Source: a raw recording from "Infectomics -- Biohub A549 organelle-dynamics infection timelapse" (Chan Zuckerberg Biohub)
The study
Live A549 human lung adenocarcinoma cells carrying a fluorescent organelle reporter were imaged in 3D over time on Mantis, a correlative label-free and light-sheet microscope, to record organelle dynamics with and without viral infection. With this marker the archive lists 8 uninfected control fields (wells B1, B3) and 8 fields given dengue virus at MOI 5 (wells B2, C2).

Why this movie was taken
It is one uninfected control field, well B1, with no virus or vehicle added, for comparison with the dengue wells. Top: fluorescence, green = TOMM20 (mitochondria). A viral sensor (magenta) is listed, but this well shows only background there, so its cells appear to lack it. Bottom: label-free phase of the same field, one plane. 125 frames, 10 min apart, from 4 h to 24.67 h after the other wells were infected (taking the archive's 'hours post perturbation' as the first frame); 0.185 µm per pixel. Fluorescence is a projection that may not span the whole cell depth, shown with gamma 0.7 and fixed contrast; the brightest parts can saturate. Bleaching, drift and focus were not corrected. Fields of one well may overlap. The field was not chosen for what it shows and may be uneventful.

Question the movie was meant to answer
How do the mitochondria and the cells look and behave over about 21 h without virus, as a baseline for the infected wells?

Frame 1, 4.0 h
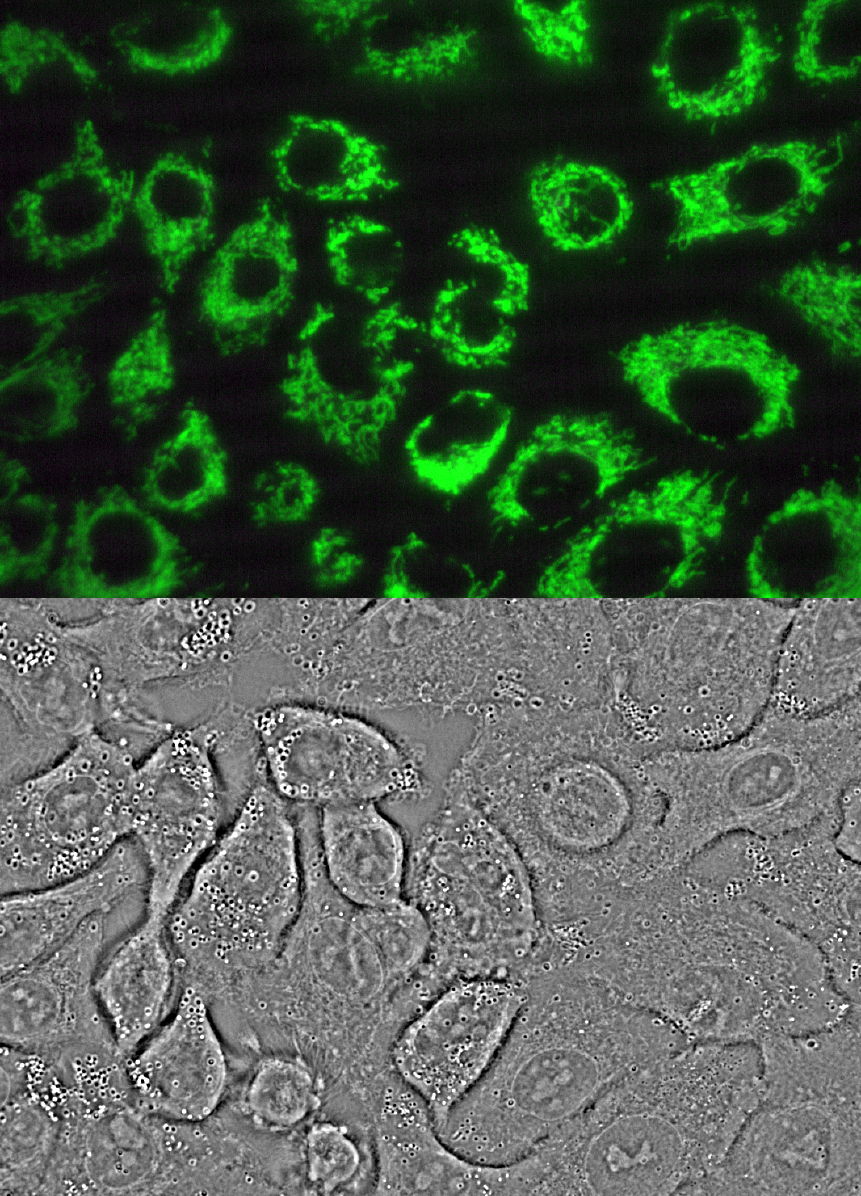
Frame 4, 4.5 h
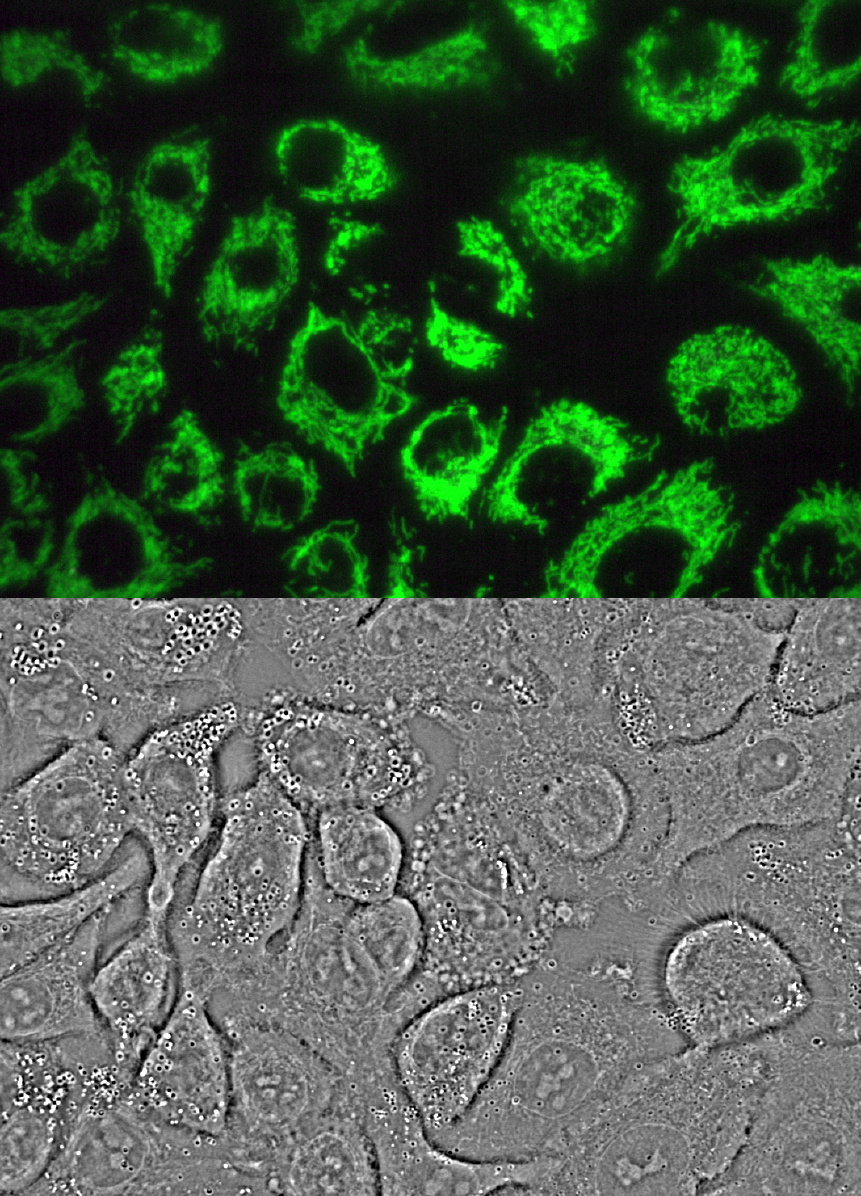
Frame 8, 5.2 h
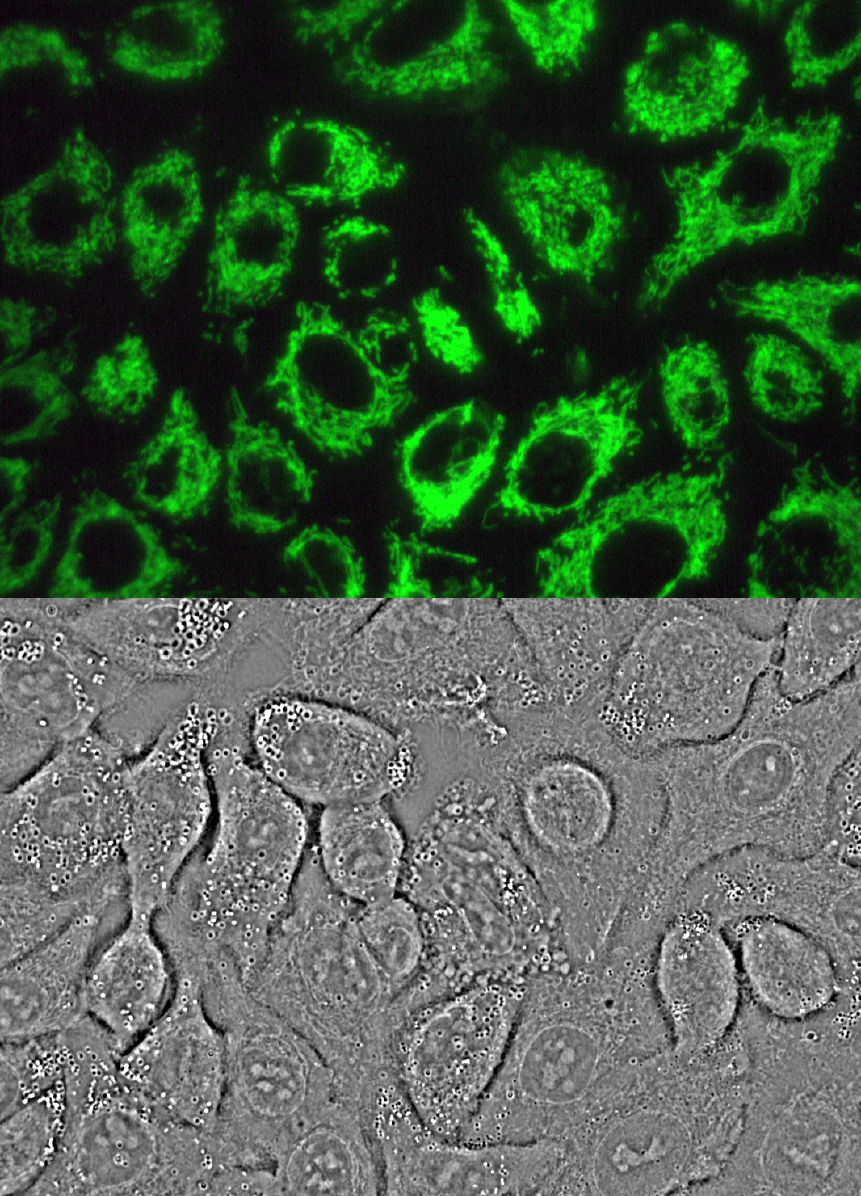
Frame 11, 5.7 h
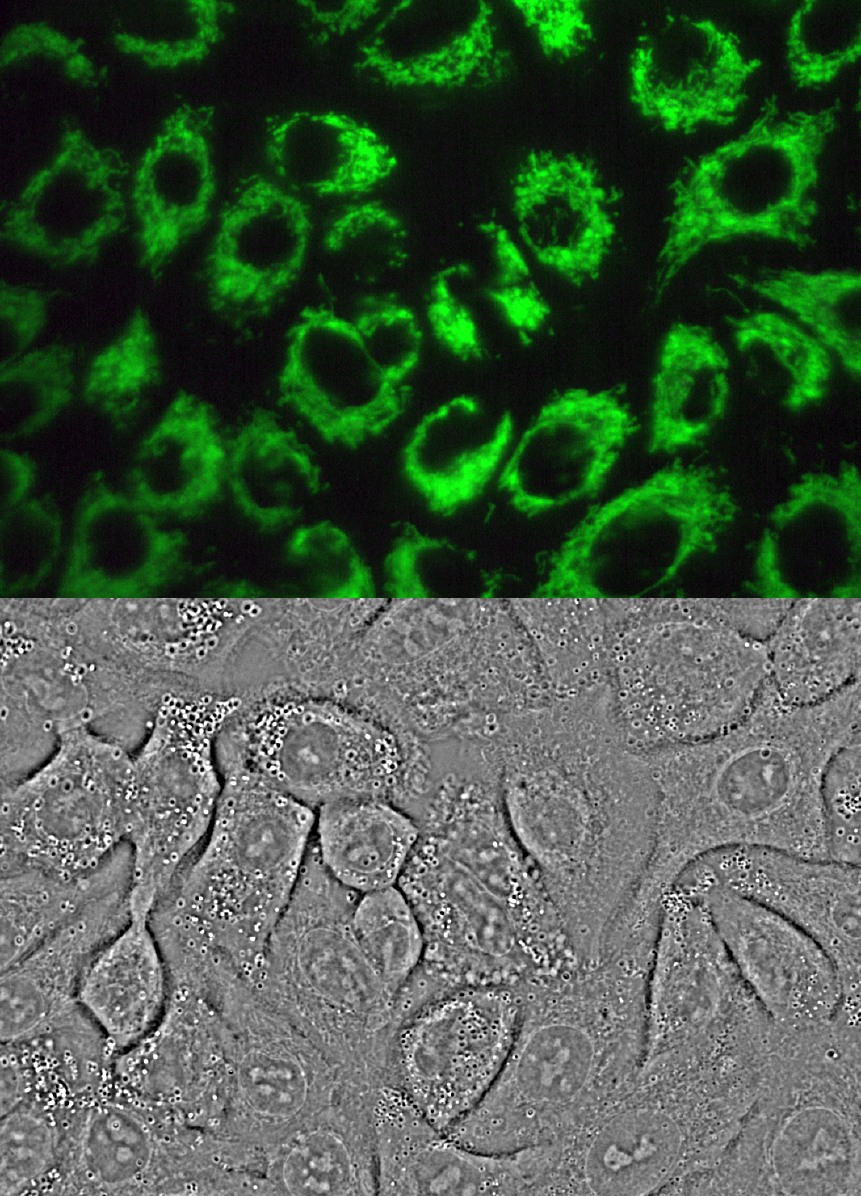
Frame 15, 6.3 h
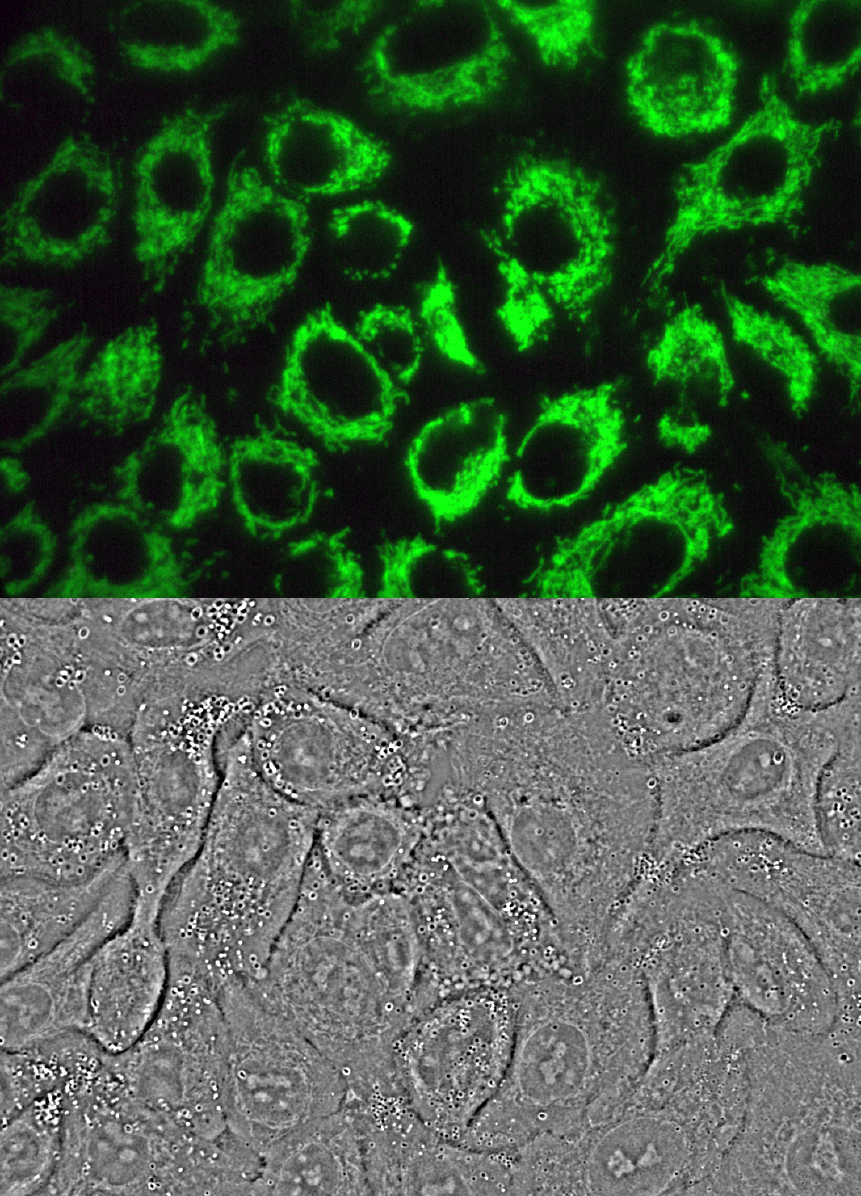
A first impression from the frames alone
Uninfected interphase mitochondria gradually change from tubules to short rods and dots over 21 h. Flat interphase cells carry long TOMM20-outlined tubules in the first hours. By about 19-25 h most carry short, bead-like pieces. The average traced length in my notes falls from about 2.9 to 2.4 µm. A cell that never divides also shortens, so newborn cells alone do not explain it. Other fields, including dengue fields, shorten about as much, so a simple fragmentation readout could be mistaken for infection. Nutrient depletion, light stress or a shift in the fusion-fission balance are guesses. Bleaching could also make thin tubules trace as broken pieces.

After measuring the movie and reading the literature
Mitochondria shorten over 21 h without virus
In uninfected lung cancer cells filmed every 10 minutes for 21 hours, the mitochondria slowly change from long threads to short rods and dots, in all four control fields measured and about equally in two dengue fields, so a simple fragmentation score could be mistaken for infection.

The cause of this change cannot be tested here: every field was lit on the same schedule while its medium aged, and no unlit, freshly fed or Drp1-inhibited field or 3D stack is available. What can be tested is whether the change is there, and it is.

Over 21 hours without virus, the mitochondria of these A549 cells lose length. Early frames show flat cells filled with winding TOMM20-outlined tubules, later frames mostly short rods and beads. A triangular cell at the right edge makes the same passage and keeps one undivided nucleus in all 31 phase frames checked. Some cells, such as the binucleate one, already carry rods early on.

Skeleton length per traced object falls in 2-hour bins from 4.7 to 3.2 µm and flattens after about 18 h. It falls in 6 of 6 fields, four uninfected and two dengue, from three wells. Early frames matched to late brightness and noise, with or without blur, keep their long values in all six, while cutting tubules artificially shortens them. So bleaching, which the reader feared, is not the explanation.

Several results count against a simple account. Branch length, nearest the reader's own measure, barely moves, and 2.9 to 2.4 µm was not reproduced. In the emptiest image tiles there is no fall in two of six fields and only a small one in two more. The tracked cell also spreads less with time. The projection may not span the whole cell, so tubules seen end-on in thicker cells could contribute. Against this as the whole cause, isolated peripheral mitochondria shorten and round up in 4 of 4 control fields. Ring-like outlines appear late by eye, but swelling was not demonstrated.

Light is plausible: twelve hours of blue light turns tubules to dots in R28 cells through Drp1 (PMC6277708), the nearest known result. Medium history is equally plausible (PMC13762018). Bright and dim regions shorten alike, which gives no support to damage through the label.

What is new is modest: the size and course of the drift in these fields, and that the dengue fields shorten as much. A fragmentation score on this plate needs its time-matched control. Isolated mitochondria stay less round in the two dengue fields, which dimming alone does not mimic, but that is one well and one field began lower.

The record reports none of this and no paper was found. A field first lit at 20 h, one given fresh medium, and the 3D stacks would separate the causes.

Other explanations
1. Bleaching, noise or defocus: does not reproduce it in 6 of 6 fields; about 3%.
2. Taller or less spread cells showing tubules end-on in a projection that may not span the cell: not excluded. For: the tracked cell spreads less from about frame 50 and the emptiest tiles do not fall in 2 of 6 fields. Against: isolated peripheral objects shorten or round in 4 of 4 control fields and sparse fields show dots by eye. As main cause about 10%; needs 3D stacks.
3. Newborn and dividing cells: contribute, but one cell without division also shortens; one cell only. As sole cause about 2%.
4. Swelling into rings, as after uncoupling (PMC5762872): by eye only, measurements do not support it in the control; about 15% as an added component.
5. Dengue as the cause: rejected for this field, 4 of 4 uninfected fields shorten.
6. Local crowding alone: less likely, since the sparse control fields fall as fields; not excluded as a contributor because of their emptiest tiles.

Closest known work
Nearest: PMC6277708 (opened, passages): blue light for 12 h turns tubules to dots in R28 cells, blocked by Mdivi-1 or Drp1 knockdown. Same shape change and hours-long scale; differs in cell, continuous LED light and having unlit controls. Left as new here: only the size and course of the drift in untreated A549 fields of this dataset, and its equality with the dengue fields.
PMC13762018 (opened, passages): HEK293 over 4 days; medium replacement and glucose alter TOMM20 amount and mitochondrial size. Supports medium history; no live imaging.
PMC4696832 (opened, passages): dengue protease cleaves mitofusins in A549, and expressing it gives short mitochondria. Same cell and virus; here uninfected fields shorten as much.
PMC5762872 (opened, passages): uncoupler rounds tubules within 10 min without fission; differs in speed and drug.
PMC8114953 (opened, passages on mitochondria): review of phototoxicity readouts; no such curve in the passages read.
Abstracts only, not opened: PMC10620154, PMC7718758.

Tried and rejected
Branch length: insensitive. Strict ring template: almost no hits at any time. Compact-blob profiles: no more hollow late. Round-lumen count: falls in the main field, rises in the two dengue fields; no positive control, so absence of rings is not proven. Isolated objects by absolute brightness: noisy and dependent on brightness, replaced by a field-relative cut. Brighter cells fragmenting more: no, brighter tiles trace longer at all times, partly because dense areas merge. Tiles matched by fill, to test crowding: 6 of 6 fall in fuller tiles, only 2 of 6 clearly in the emptiest.

